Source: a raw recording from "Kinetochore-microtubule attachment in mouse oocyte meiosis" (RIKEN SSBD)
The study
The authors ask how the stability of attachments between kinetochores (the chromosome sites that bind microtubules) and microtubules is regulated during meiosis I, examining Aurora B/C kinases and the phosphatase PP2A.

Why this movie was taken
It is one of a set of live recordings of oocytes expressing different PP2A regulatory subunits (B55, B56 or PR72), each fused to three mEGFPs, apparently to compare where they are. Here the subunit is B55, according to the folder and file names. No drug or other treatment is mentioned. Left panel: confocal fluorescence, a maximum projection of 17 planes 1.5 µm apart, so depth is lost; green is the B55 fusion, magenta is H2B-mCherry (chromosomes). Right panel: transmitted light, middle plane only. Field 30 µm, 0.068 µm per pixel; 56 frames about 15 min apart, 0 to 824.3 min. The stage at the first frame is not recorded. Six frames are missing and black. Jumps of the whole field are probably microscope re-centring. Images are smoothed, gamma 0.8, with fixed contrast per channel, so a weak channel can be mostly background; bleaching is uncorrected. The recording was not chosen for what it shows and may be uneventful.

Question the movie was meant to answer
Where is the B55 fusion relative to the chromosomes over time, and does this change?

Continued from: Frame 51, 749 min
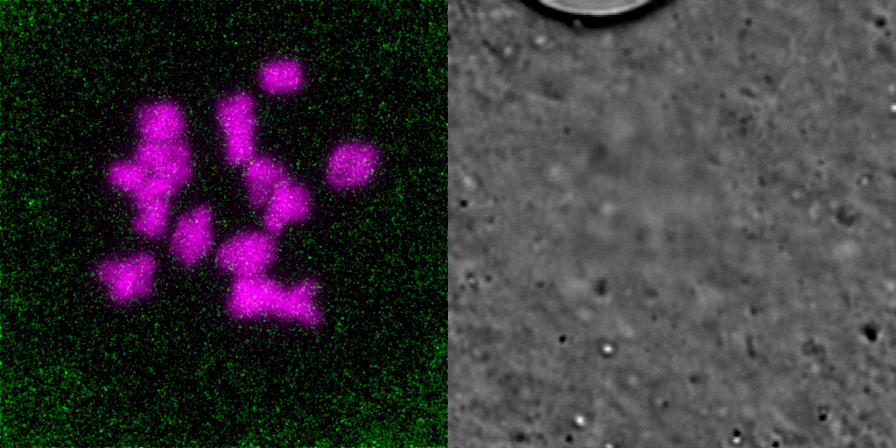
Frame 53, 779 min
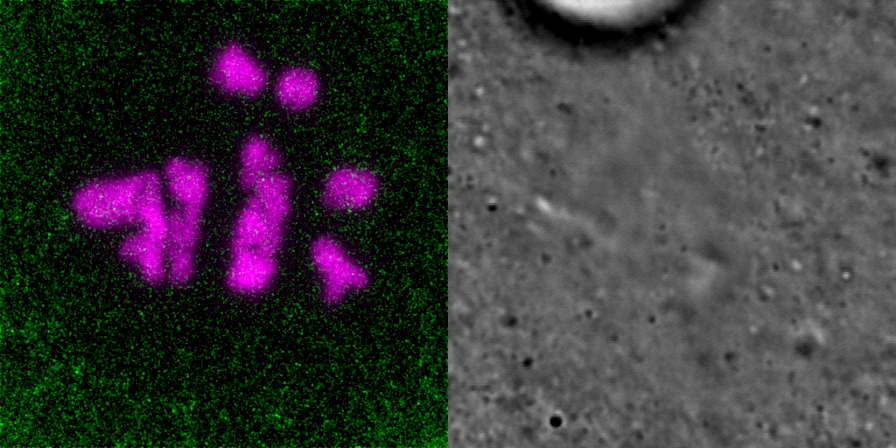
The oocyte begins to line up part of its chromosome set, but more than three hours after its nuclear barrier failed it still has no ball or single plate. The set stays about 20 µm across. Within it, a round H2B-mCherry body joins the end of the central chain, making a column about 10 µm long, roughly parallel to two shorter rows in the neighbouring cluster. Early spindle microtubules could produce this order, but so could a chance view of a rotating group, and several bodies remain outside it.

Local movement is clearer. The waisted body of 749 min probably moves beside a round outlier by 764 min, then the two part slightly and it looks shorter. As it did not split, one bivalent tilting fits better than two end to end. A forked body also separates from its neighbour and approaches the oval loner.

B55 remains sparse around the chromosomes, brighter in distant cytoplasm and not enriched on them.

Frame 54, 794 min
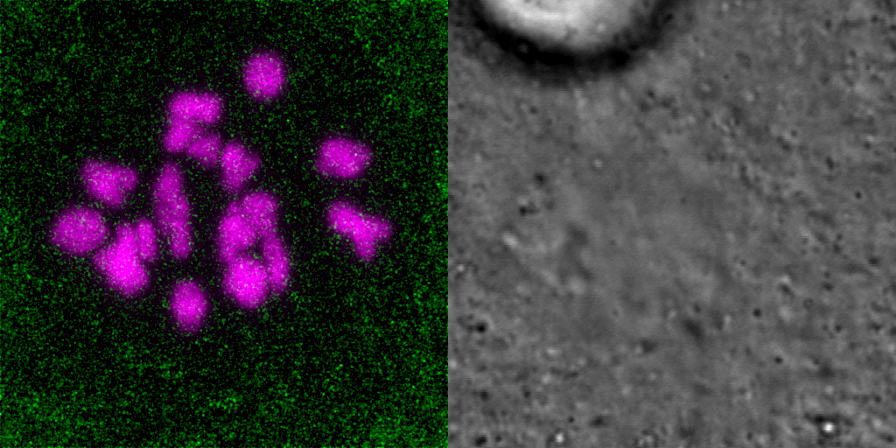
The oocyte has not kept the partial line-up of 779 min, and the chromosome set opens again, to about 23 µm. The central column breaks: a body at its upper end separates and the remainder becomes a cluster around a small gap. The neighbouring rows come apart into individual bodies. My early-spindle reading of that order is therefore weakened, and no ball or plate has formed about three and a half hours after barrier failure.

Part of the motion is shared. The outliers on different sides, the probable slender body and the oil droplet all swing the same way by roughly 15 degrees, so the oocyte or its central cytoplasm probably turned. Rigid turning in this plane cannot open gaps between neighbours, so tilting in depth or local forces from unlabelled microtubules or actin must contribute. The oval and forked outliers remain recognisable, neither joining the main group.

B55 remains sparse in this granule-poor zone, without enrichment on chromosomes.

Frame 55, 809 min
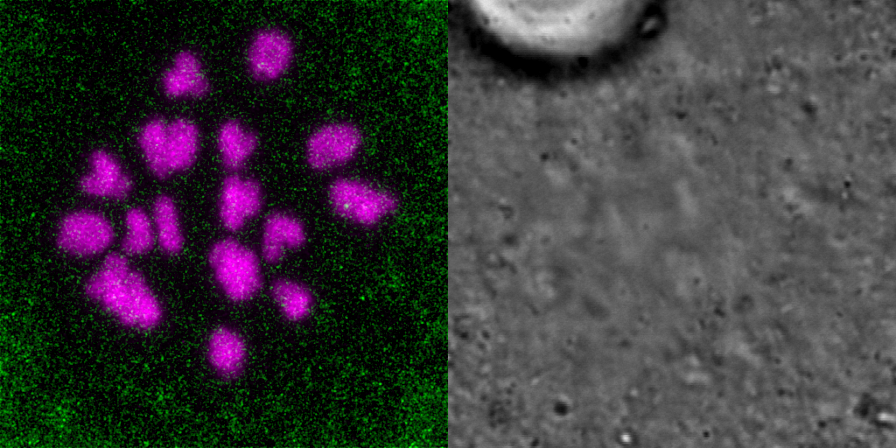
The oocyte spreads its chromosomes into a more even array, still with no ball or plate almost four hours after barrier failure. The clusters seen at 794 min open into separate bodies: the one around a small gap becomes about four, so much of that crowding was overlap or passing contact rather than stable association. About 16 H2B-mCherry bodies are now distinct, and a heart-shaped and an elongated one are probably overlapping pairs, which brings the count near the 20 expected bivalents.

The spreading is mainly along one axis. Outliers nearest the oil droplet move toward it and the lowest body moves away, adding about 4 to 5 µm, while the width across that axis stays near 23 µm. A flattened group tilting to face the viewer fits this, but microtubules pushing bivalents outward could contribute. The long slender body now looks about a third shorter, consistent with tilting or loss of an overlapping neighbour.

B55 remains sparse around the chromosomes and brighter toward distant cytoplasm, with only noise-level specks on them.

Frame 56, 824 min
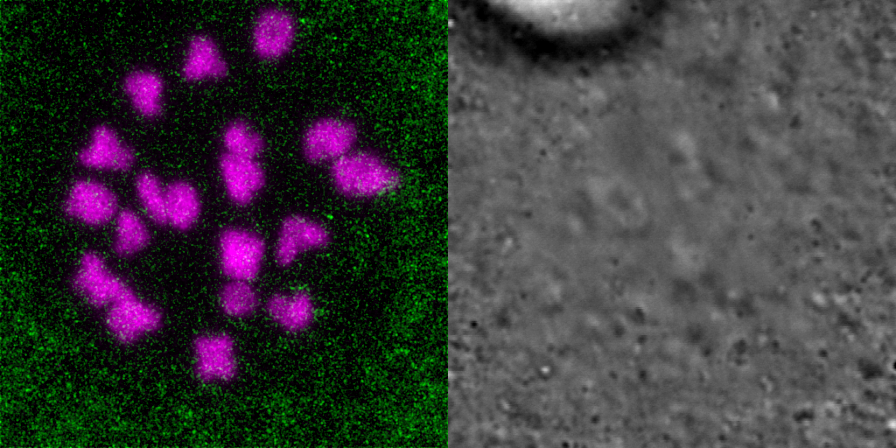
The oocyte still moves its chromosomes individually without gathering them, about four hours after barrier failure. The heart-shaped body disappears: one lobe probably moves about 4 µm toward the oil droplet and the other a similar distance the opposite way, ending beside the slender body. The elongated body now shows two touching parts, and a dimmer one appears beside the brightest central body. About 19 H2B-mCherry bodies can be counted, so overlapping bivalents explain the earlier shortfall better than homologue separation does. Two other pairs draw together. Tilting of chromosomes at different depths could produce these opposite shifts, as could local pulling by unlabelled microtubules or actin.

The set spans roughly 25 µm and encloses more area than at any time since 600 min. This does not show a delayed spindle: other oocytes in the set, including a B56 one, still span about 20 to 23 µm some four hours after breakdown and tighten only from about five hours. This group is slightly wider, and a ring or plate seen face-on could also look this open.

B55 entered when the barrier failed but stays sparse around the chromosomes, at about a third of the displayed level in distant cytoplasm, and the movie ends without convincing enrichment on them.

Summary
A prophase-arrested mouse oocyte keeps its cytoplasm and nucleus apart until Cdk1 activity dismantles the envelope and drives bivalent condensation. Cytoskeletal forces then organise the chromosomes. Here the nucleus held B55 largely outside for over nine hours while its envelope flexed and its chromatin clumps moved. Clumps slowly gave way to more diffuse chromatin, which by 510 min was a coarse network withdrawn from part of the envelope, possibly the start of condensation. Between 570 and 585 min the barrier failed, the nucleolus disappeared and B55 reached the chromosomes. Condensing bodies were distinct by 599 min and compact rods by 629 min, while envelope remnants persisted, with a probable strand still visible at 719 min. The area enclosed by the chromosomes fell from about 320 µm² at 599 min to 190 at 674, stayed near 200 to 260 until 779, then rose to about 380. By 824 min about 19 bodies lay in an open array roughly 25 µm across, with no homologue separation or polar body in view. Seen face-on, a plate or ring of bivalents could look like this. Companion oocytes were also open four hours after breakdown and tightened later, so the movie ends in prometaphase, with no evidence of spindle delay.

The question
B55 was mainly cytoplasmic and reduced over the intact nucleus. At barrier failure it spread in, and at 585 and 599 min its level between chromosomes matched cytoplasm. By 614 min it was lower there again, about half the displayed level farther out, and stayed low to 824 min. It never showed convincing enrichment on chromosomes. The measure that found none detects clear chromosome-associated signal late in a companion B56 recording, so strong, lasting B55 recruitment is unlikely in this period. Weak kinetochore or spindle binding cannot be excluded, because the signal is dim, depth is lost and neither structure is labelled. The movie ends before spindle maturation, and late in another B55 recording the signal appears brighter on both sides of the chromosome plate, so later stages may differ. Immunostaining elsewhere put endogenous B55α mainly in the nucleus before breakdown and throughout the oocyte after it (PMC5432312); the fusion's nuclear exclusion may therefore reflect its isoform, expression or bulky tag. The movie also does not test whether B55 affects attachments.

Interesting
1. B55 first equalises (585 to 599 min), then becomes sparse in the granule-poor zone around the chromosomes (614 to 824 min). Spindle, membranes or persistent nuclear material might exclude it, or organelle-rich cytoplasm might retain it. One companion B55 oocyte developed a similar zone, but over two to four hours. The pattern is fairly secure, its cause is not. Free 3mEGFP, tubulin and membrane markers, with FRAP in single planes, would test this.

2. The oocyte resumed meiosis more than eight hours after companion B55 oocytes, which broke down within the first hour or had already done so. Since they also express the fusion, B55 expression alone does not explain the delay; its dose or the oocyte's maturity might. Confidence in a cause is low. Timed release with control, B55-overexpressing and B55-depleted oocytes, plus DNA staining, would help.

3. Chromosomes spread into an even array by 809 to 824 min. This could be a ring or plate viewed face-on, or bivalents not yet gathered. The spread is clear, the geometry is not. The original z-stacks could separate these, and tubulin and kinetochore labels would show the spindle and its attachments.

